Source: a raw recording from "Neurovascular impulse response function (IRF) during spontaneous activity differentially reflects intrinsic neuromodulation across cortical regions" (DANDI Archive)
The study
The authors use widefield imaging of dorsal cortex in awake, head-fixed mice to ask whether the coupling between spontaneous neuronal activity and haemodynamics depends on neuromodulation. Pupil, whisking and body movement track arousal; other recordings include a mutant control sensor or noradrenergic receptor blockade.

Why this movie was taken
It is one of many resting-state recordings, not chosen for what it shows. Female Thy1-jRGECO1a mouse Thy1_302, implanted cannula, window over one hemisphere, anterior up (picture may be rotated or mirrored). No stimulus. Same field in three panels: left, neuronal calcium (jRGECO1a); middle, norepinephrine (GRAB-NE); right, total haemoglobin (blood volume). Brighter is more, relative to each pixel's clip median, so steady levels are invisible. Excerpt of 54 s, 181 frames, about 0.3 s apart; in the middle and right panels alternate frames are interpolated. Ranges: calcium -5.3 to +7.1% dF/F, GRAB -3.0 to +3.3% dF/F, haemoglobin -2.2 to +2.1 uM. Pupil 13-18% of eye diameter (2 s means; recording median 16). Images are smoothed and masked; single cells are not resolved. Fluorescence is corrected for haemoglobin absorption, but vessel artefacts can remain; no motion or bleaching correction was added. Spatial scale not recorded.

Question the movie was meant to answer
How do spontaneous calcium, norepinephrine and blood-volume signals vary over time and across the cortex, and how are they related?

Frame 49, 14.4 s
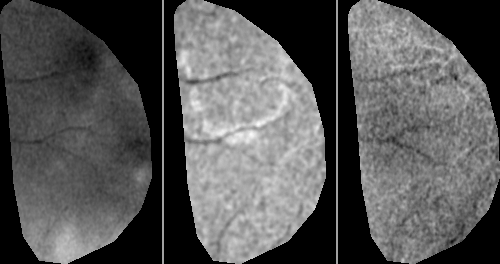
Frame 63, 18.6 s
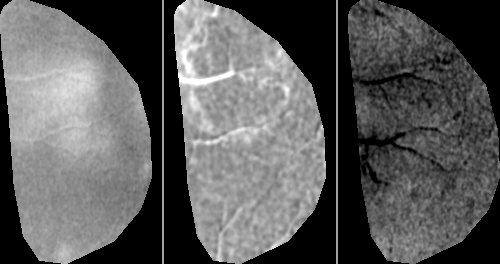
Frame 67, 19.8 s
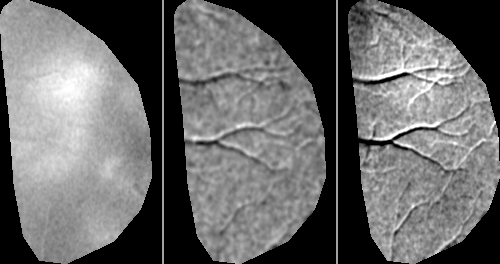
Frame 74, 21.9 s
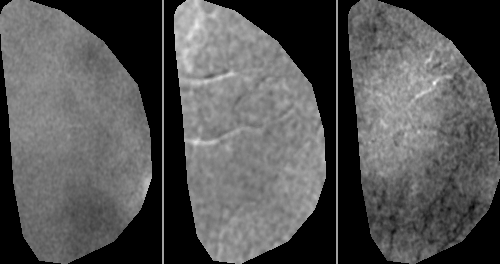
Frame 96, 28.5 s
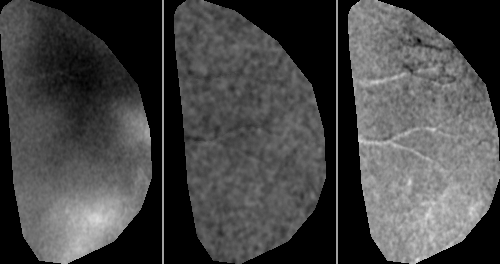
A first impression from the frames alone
Intense bursts and deep silences of the anterior-central territory stop at the same sharp lateral border. Seen: calcium is highest here at 18.6, 19.8 and 42.3 s and among its lowest here at 14.4, 28.5, 29.1, 39.9 and 50.7 s. The lateral edge is steep and falls at about the same near-anteroposterior line at 18.6 and 42.3 s (active) and at 14.4, 29.1, 39.9 and 50.7 s (silent). At 28.5 s the edge is more diffuse. Inference: this could be one module that switches up or down as a unit, bounded by an areal border such as motor against somatosensory cortex, with input or inhibition that does not cross it. The notes treat the bursts and withdrawals separately and do not mention a shared border.

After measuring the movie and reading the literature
Bursts and some dips share one edge
In one recording of a resting mouse, 7 of 8 brief rises and 6 of 8 brief falls of neuronal activity in the front-middle cortex stop at about the same line along the front part of its outer side, which may be a boundary between brain areas, but the falls did not repeat this in four other recordings.

Spontaneous cortical activity in this resting mouse rises and falls in patches. The first reader noticed that bursts and dips in the front-central cortex end laterally at one line. In this clip that holds along the front part of the line. It did not repeat for dips elsewhere, and the two do not fill one territory.

To avoid choosing frames by their edge, I took eight peaks and eight troughs by medial calcium level. In the front half, 7 of 8 peaks and 6 of 8 troughs have their steepest step within 3 px of the line traced in the peaks. Ordinary frames do so 30% of the time for dips, and random draws of eight frames reach six in 1%. A line traced in either set predicts the other within 2 px.

Further back, 0 of 8 troughs and 3 of 8 peaks meet the line. Bursts reach far back; dips are shorter and cross the line, with 17% overlap. Frame 96, a deep dip, crosses it. The two sides correlate at 0.81. Activity is therefore scaled differently across the line rather than confined.

Could processing produce it? Brightness is relative to each pixel's median, and the raw baseline is not available. Frame-to-frame changes, free of the median, keep 6 of 8 troughs over 6 frames but only 3 of 8 over 3 frames, and 3 of 8 peaks either way, near background. Removing haemoglobin pixel by pixel keeps 6-7 troughs on a fixed line but only 3-5 peaks; a retraced line moves and loses all troughs. Against a static edge, frame 97 shows the lateral side high and the medial side not, and frames 92-93 show only a strip along the line. The ring in the norepinephrine channel lies 6-20 px lateral, and the blood-volume difference follows calcium with a peak at 1.2 s.

In the other movies level-selected troughs met a front line in 0 of 8 (Thy1_332, each side), 2 of 8 and 0 of 8 (two sessions of this mouse); Thy1_306 shows no clear edge by eye. Step-selected frames looked more alike, but that choice is biased.

The best explanation is a functional border in sensorimotor cortex. Which areas it separates, and whether inhibition or input stops there, is untested. The record does not mention it and the article was not found. Region-shaped calcium components are established. What is left as new is small: some dips share an edge with bursts, in one clip.

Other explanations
(a) Coincidence of variable local events, at least for dips: about 20%. For: 8 troughs from one 54 s clip, modest effect, no unbiased repeat. Against: 6 of 8, p = 0.01; cross-prediction within 1-2 px.
(b) Static gain or baseline edge, including the per-pixel median subtraction: about 10%. For: the raw baseline cannot be seen; the change-based test is weak for peaks; the GRAB channel has a ring here. Against: the ring peaks at x = 105-112 over rows 52-106, 6-20 px lateral, and curves away; sign reversal in frame 97; strip in frames 92-93; the 6-frame change keeps 6 of 8 troughs.
(c) Vessel or haemoglobin correction: about 5%. For: pixelwise removal of haemoglobin reduces weak peaks to 3-5 of 8 on a fixed line, and when the line is retraced after removal it moves to x = 88 in front and trough hits fall to 0 of 8. Against: on the fixed line troughs stay at 6-7 of 8 after pixelwise removal; large vessels in view cross the line; haemoglobin lags.
(d) Active inhibition bounded at the border: not testable; dips are decreases from the clip median only.

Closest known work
Nearest opened: PMC7179949 (LocaNMF; passages read). Same: mouse widefield calcium decomposes into components anchored to Allen regions, similar across sessions and mice, which can extend past atlas borders. Differs: task data; the passages read do not compare edges of rises and falls.
PMC5648115 (passages read): spontaneous calcium forms focal functional networks in awake mice. Differs: correlation maps, not edges of single events.
PMC11177117 (passages read): four-channel jRGECO1a/GRAB system, Allen registration, region averages; no edge analysis in the passages read.
PMC5328594 (spontaneous mesoscale motifs; abstract only). PMC13331482 (neuron response properties intermingled across sensorimotor area borders; abstract only).
PMC3928052 (motifs defined by regional axonal projections) could not be opened.
Left as new: only that dips and bursts share the front half of an edge, in one clip.

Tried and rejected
- High and low gradient maps, 18 frames each: r = 0.54, but row-wise edges differ by a median 8 px because low frames lose the edge behind row 105; replaced by peak/trough events.
- Step-selected frames as evidence of repetition: set aside as biased after the level-selected test gave 0 of 4.
- GRAB ring as the source: rejected on position.
- Retracing the line after haemoglobin removal moved the line itself, so it was repeated on a fixed line. Both results are reported. Removal with one gain for all pixels changed nothing, but that gain was near zero (0.017), so it is not informative.
- Local +-5 px decorrelation marks the line only at rows 50-75: over most of its length it is an amplitude step rather than a change of time course.
- Processing: every third calcium frame, 0.8-1.5 px smoothing and the excerpt do not create a localised edge but limit events to 54 s; median subtraction is treated under rival (b).
- Allen registration and raw baseline: not possible.

